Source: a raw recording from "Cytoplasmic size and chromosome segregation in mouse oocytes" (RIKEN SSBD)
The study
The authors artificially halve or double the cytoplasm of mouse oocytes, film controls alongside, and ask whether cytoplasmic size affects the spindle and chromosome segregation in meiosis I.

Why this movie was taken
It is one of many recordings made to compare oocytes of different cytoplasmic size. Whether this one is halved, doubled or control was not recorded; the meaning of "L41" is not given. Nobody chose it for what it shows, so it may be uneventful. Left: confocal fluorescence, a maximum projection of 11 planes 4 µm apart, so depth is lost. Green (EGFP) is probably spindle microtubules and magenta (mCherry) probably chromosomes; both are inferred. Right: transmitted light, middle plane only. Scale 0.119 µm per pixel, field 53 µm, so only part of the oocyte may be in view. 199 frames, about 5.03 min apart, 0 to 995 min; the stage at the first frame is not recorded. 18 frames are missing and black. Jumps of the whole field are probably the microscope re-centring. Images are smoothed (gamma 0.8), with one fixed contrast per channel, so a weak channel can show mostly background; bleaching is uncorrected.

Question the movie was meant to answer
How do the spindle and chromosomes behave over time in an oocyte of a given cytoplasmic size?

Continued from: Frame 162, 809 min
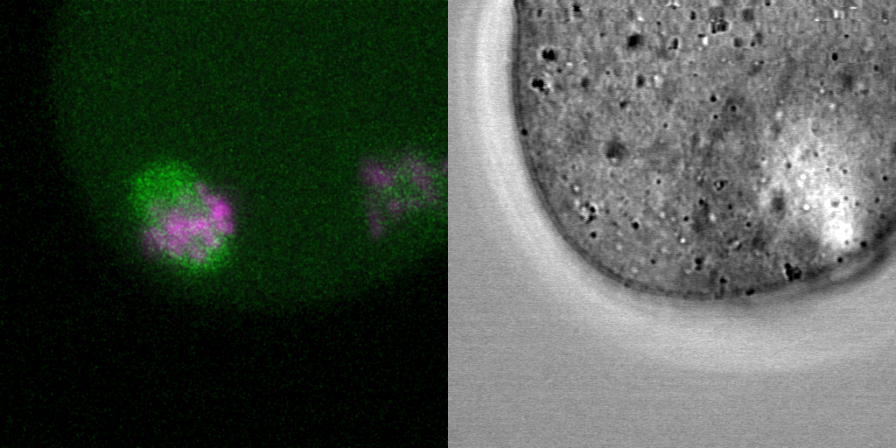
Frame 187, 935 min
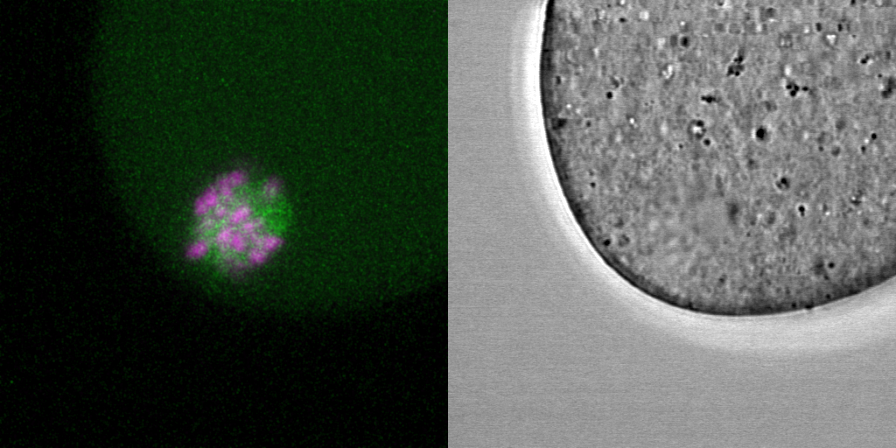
The oocyte is keeping its retained chromosomes on a meiosis II spindle, with no sign of sister chromatid separation. At 829 min they still form a lumpy band across the spindle, with the microtubule lobe unequal on its two sides. The band broadens by 874 min, tilts at 894 min, and by 915 min opens into a disc of discrete bodies about 11 µm wide over a rounded microtubule area. At 935 min microtubules show clear of chromosomes mainly on one side, and the stronger lobe has changed sides. A spindle turning nearly end-on explains this best, and argues against a fixed polar asymmetry, but loss of alignment would look similar, so metaphase II remains probable rather than established.

In other mouse oocytes, Emi2 restrains APC/C and holds metaphase II until fertilisation; holding as one set fits that, though too briefly to prove arrest.

The chromosomes stay about 8–10 µm from the cortex. The polar body's set leaves the field by 829 min, probably as the oocyte rolls, so its fate is unknown.

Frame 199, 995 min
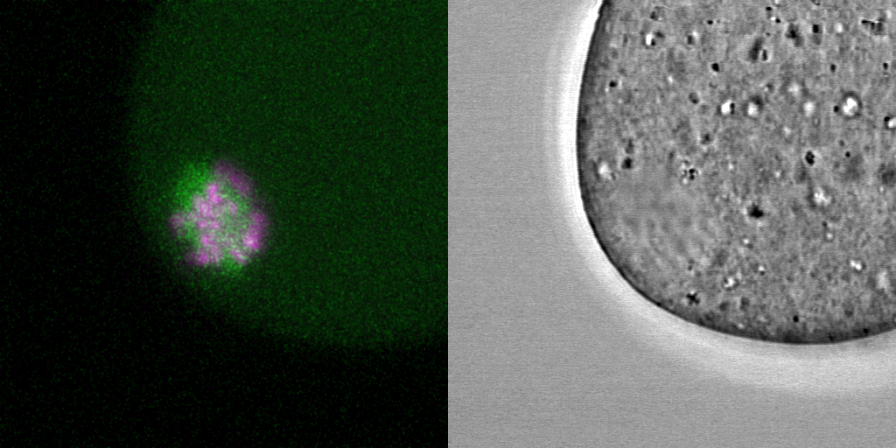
The oocyte ends the recording still holding its retained chromosomes as one set on a meiosis II spindle, with no sister separation. Through 965 min discrete bodies remain spread over a disc about 11 µm wide. At 975 min microtubules emerge clear of one side, and by 985 min they flank a broad chromosome band at both ends of a spindle about 15 µm long, close to its length at 809 min. This recovery strengthens the end-on interpretation over spindle collapse. By 995 min the view is oblique again, probably because the oocyte rolls or the spindle pivots.

The band at 985 min is about 8 µm thick, so either tilt or incomplete alignment keeps metaphase II probable rather than certain. Holding for over three hours since the spindle formed fits Emi2-dependent arrest, though neither APC/C nor Emi2 is reported. The chromosomes stay about 8–9 µm from the cortex, without clear migration. Whether the first division shared chromosomes equally, and how cytoplasmic size affected it, remains unresolved here.

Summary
A mouse oocyte uses one cytoplasm for two divisions, rebuilding its acentriolar spindle between them without an interphase. The first oocyte loses its germinal vesicle within the first 5 min and gathers microtubules around its chromosomes by 50 min. From about 65 min the field shows a neighbour. Its microtubule mass, round at 60–65 min, becomes a bipolar spindle up to 28 µm long by about 156 min. Its bivalents go from a probable belt to a metaphase-like plate by 397–442 min, stretched pole to pole as if bi-oriented, while the spindle compacts to about 20 µm.

The bivalents stay one set until at least 618 min while the spindle tilts repeatedly. Homologues part by 628 min and are about 16 µm apart at 633 min, fitting synchronous loss of arm cohesion. The spindle meanwhile swings pole-first and moves outward, so that its midpoint reaches the cell edge by 648 min. A polar body pinches off there by 648–663 min, tethered by a probable midbody. From 724 min the retained chromosomes loosen. A second bipolar spindle forms by 764–809 min and holds them as one set to 995 min, probably in metaphase II arrest.

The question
The movie answers this partly. It shows the order and timing of spindle assembly (60–156 min), alignment (312–442 min), anaphase (by 628 to 638 min), polar body formation (633–663 min) and meiosis II spindle assembly (739–809 min). Two small bodies trail at 633 min, but no chromosome remains visible between the sets by 638 min, so segregation looks largely orderly. Equal chromosome numbers cannot be confirmed, and tilt limits judgement of alignment and spindle length.

It cannot show an effect of cytoplasmic size: the treatment is unrecorded, the apparent diameter of about 50–55 µm only suggests a halved oocyte, and there is no identified control. The neighbour's nuclear breakdown was missed, so its exact timing is unknown.

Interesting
1. The oocyte divides without long prior migration: its chromosomes lie about 14 µm from the nearest visible cortex early on and 11 µm just before anaphase, on a spindle more parallel than perpendicular to it. Between 628 and 648 min the axis turns by more than 50° and the midpoint moves about 9 µm outward, while the inner set stays 11–12 µm deep after 638 min. This resembles the F-actin-driven migration after anaphase onset in other mouse oocytes, which can replace earlier migration (PMC6168559). Confidence is moderate, as depth is lost and actin is unlabelled. Test with three-dimensional tracking across oocyte sizes and formin inhibition at anaphase.

2. The polar body's chromosomes stay a compact plate or ring until about 754 min, then scatter by 764–769 min, some 40 min after the egg's loosen and without a clear spindle. The polar body may inherit or receive Cdk1 activity but lack enough spindle components. The late scattering is clear; the cause is a guess. Test with a Cdk1 sensor in both cells and by laser-cutting the bridge early.

3. The meiosis II microtubule mass goes from a ball to its full length in about 25 min (749–774 min). In meiosis I the mass becomes oval just as quickly but takes about 90 min (60–151 min) to reach full length. Faster second spindles are known in mouse oocytes and attributed to factors that rise by meiosis II (PMC7253481). The spindle later measures about 16 µm rather than 20. Confidence is moderate for speed, low for length. Test by measuring untilted spindles and microtubule growth in three dimensions.

